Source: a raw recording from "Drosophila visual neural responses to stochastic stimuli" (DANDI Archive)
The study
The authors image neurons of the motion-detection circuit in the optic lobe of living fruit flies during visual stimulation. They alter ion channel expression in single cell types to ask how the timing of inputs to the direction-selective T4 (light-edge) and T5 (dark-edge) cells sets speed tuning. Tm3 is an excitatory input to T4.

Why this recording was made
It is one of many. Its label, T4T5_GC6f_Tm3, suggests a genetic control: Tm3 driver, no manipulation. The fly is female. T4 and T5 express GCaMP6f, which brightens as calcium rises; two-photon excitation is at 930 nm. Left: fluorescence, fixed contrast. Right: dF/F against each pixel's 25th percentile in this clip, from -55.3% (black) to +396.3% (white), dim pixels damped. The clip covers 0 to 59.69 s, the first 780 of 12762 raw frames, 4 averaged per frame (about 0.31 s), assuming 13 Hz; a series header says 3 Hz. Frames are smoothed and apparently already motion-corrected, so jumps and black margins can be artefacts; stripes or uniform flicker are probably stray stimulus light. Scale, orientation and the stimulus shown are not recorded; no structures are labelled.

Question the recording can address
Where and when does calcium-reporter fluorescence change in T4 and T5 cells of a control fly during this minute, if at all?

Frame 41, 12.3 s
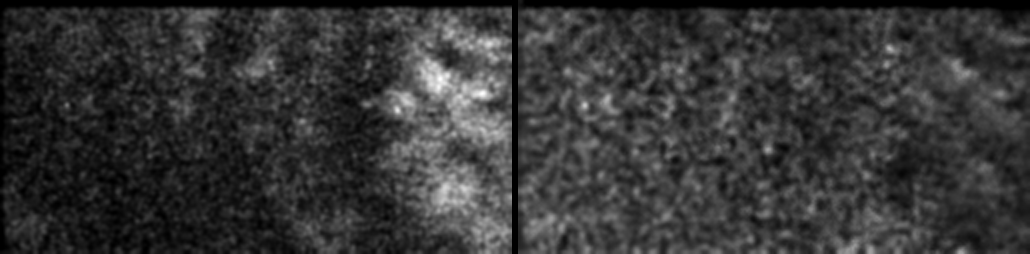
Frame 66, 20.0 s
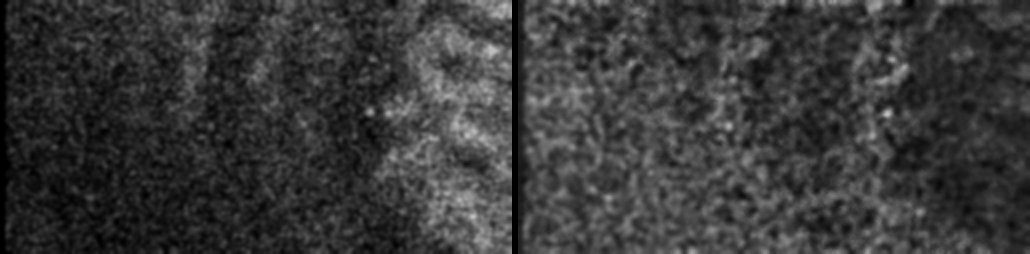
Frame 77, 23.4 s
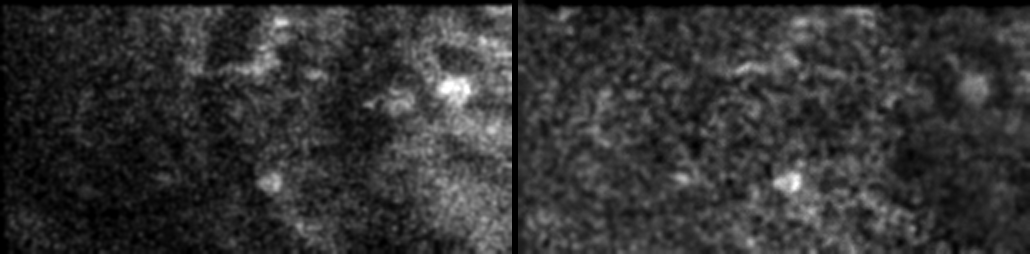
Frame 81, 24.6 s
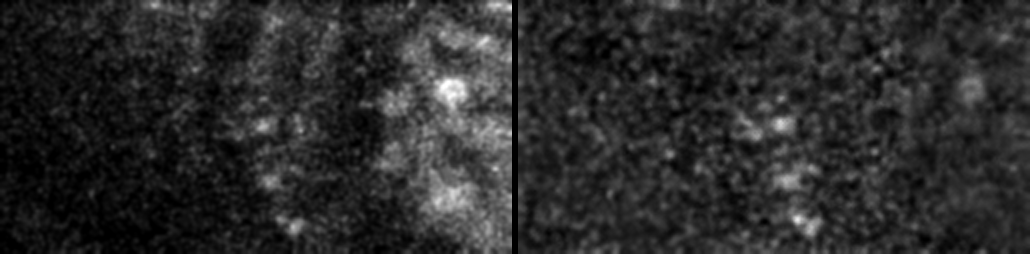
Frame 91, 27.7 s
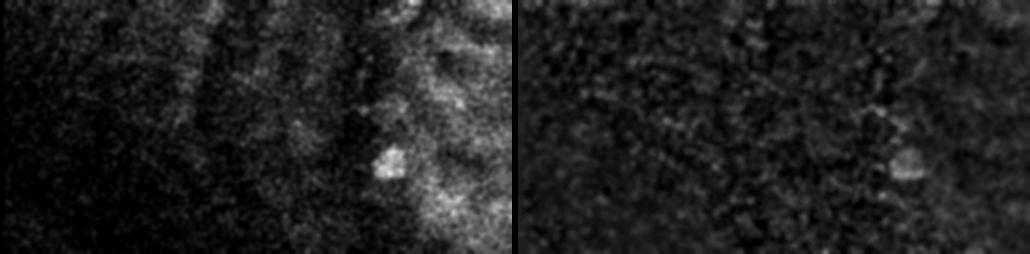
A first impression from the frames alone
Response order along the middle band alternates by cycle, so the true period is probably two light cycles. Seen: sites light inward from the far end at 10.8-11.4 s (brightening) and 23.1-24.0 s (dimming), outward at 33.5-35.7 s (brightening) and 45.8-47.7 s (dimming), and apparently inward again at 59.1-59.7 s. The order reverses after a whole brightening-plus-dimming pair, not at each polarity change. The mass also matches better 48 s apart than 24 s apart. Inference: the display runs a bright and a dark edge one way, then both the opposite way, over a retinotopic map. The puzzle is that one band responds clearly to opposite dark-edge directions, whereas a single lobula plate layer is expected to prefer one. The first and last brightening bursts cover only two or three frames, so their order is weaker evidence.

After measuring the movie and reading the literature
Edge sweep direction flips every 24 seconds
In all six flies checked, activity ran across the motion-sensing map one way for a brightening and the next dimming, then the opposite way for the following pair, most likely because the display, whose log we lack, reversed its moving edges.

The test that would settle the cause, alignment to a stimulus log over later cycles, cannot be run: no log is stored and the clips last one minute. What follows separates the order, which is seen, from the display program, which is inferred.

T4 and T5 terminals map visual space in the lobula plate, so an edge crossing the view should light a layer in order, and a reversed edge should reverse it. In the main movie's middle band all four complete events fit: inward for the first brightening and dimming (pixel rho -0.82, -0.68), outward for the second pair (+0.84, +0.94). Along a drawn band the two brightenings are nearly perfectly ordered (-0.98, +1.0), while the two dimmings are disturbed by other activity at the near end (-0.39, +0.45). The order depends on choosing the right moment: wide windows, which take in bursts from other bands, lose it in this movie, and the near part of the outer band does not follow it throughout.

The other flies are the stronger evidence. In 5 of 5, all 20 event signs agree, at nearly the same seconds, with a similar course of stray light. Six brains share no clock, so a shared display sequence is the plain cause. Bands chosen by bright-edge direction keep that preference for dark edges in 9 of 10 cases, as expected of layers holding paired T4 and T5 terminals. The exception is in other3, where dark responses are weak. Only one reversal per fly is seen; the expected return at 59 s is clear in 3 of 5 flies, so a regular 48 s cycle is likely but not shown. The first reader's point that frames match better 48 s apart holds for matched frames and fails when all are averaged.

Averaging four frames blurs 0.31 s and cannot create traverses of one to two seconds that reverse; the order also survives registration and stray-light subtraction.

The puzzle of one band answering both dark-edge directions comes down to weak bias, about 0.28 for bright and 0.27 for dark, against about 0.8 published within layers. If the four bands are the four layers, this third one should prefer upward motion, and sideways edges would drive it about equally both ways. I put that near 50%; mixed light from neighbouring layers or a diagonal edge could do the same.

The nearest paper opened begins every T4/T5 recording with bright and dark edges in four directions to identify terminals. The source paper could not be opened. The observation stands; the result is ordinary.

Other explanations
- Spontaneous or fly-generated order: about 1%. Same signs and times in 6 of 6 flies speak against it.
- Motion, averaging or stray-light artefact: about 2%. Order survives registration and background subtraction; quiet windows lack it.
- A random or longer direction sequence that happened to reverse here: about 20% as an alternative to a regular 48 s cycle. The same sequence in six files means a fixed one, not that it alternates for ever.
- For the two-way dark response: light from neighbouring layers or low signal in a dim recording, about 30%; diagonal edge relative to this fly's map, about 15%; truly poor direction selectivity in one layer, about 5%. None was separated, as layer identity and edge direction are not recorded.

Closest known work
Nearest, PMC13211874 (opened): T4/T5 recordings always start with bright and dark edges moving in four directions, used to identify axon terminals by contrast, direction and layer. Same kind of stimulus; differs in study and in number of directions.
PMC5582866 (opened): layers 1-4 prefer front-to-back, back-to-front, up, down; index about 0.8 for edges within a layer. The opposite-preferring bands fit it; the main middle band (about 0.28) is lower.
PMC5047565 (opened): sublayers for cardinal directions, two active at once for diagonal gratings.
Left as new: nothing general, only the stimulus order of this dataset's first minute.

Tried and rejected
- Wide event windows: mix in bursts from other bands and lose the order in the main movie.
- Pixelwise onset correlation between events: uninformative in main and other4.
- Full-frame lag correlation for 48 s v 24 s: depends on the frames averaged.
- Third brightening as a full test: cut off.
- Direction from stray-light shape: not clean mirror images.
- Finding the source paper by search: failed.

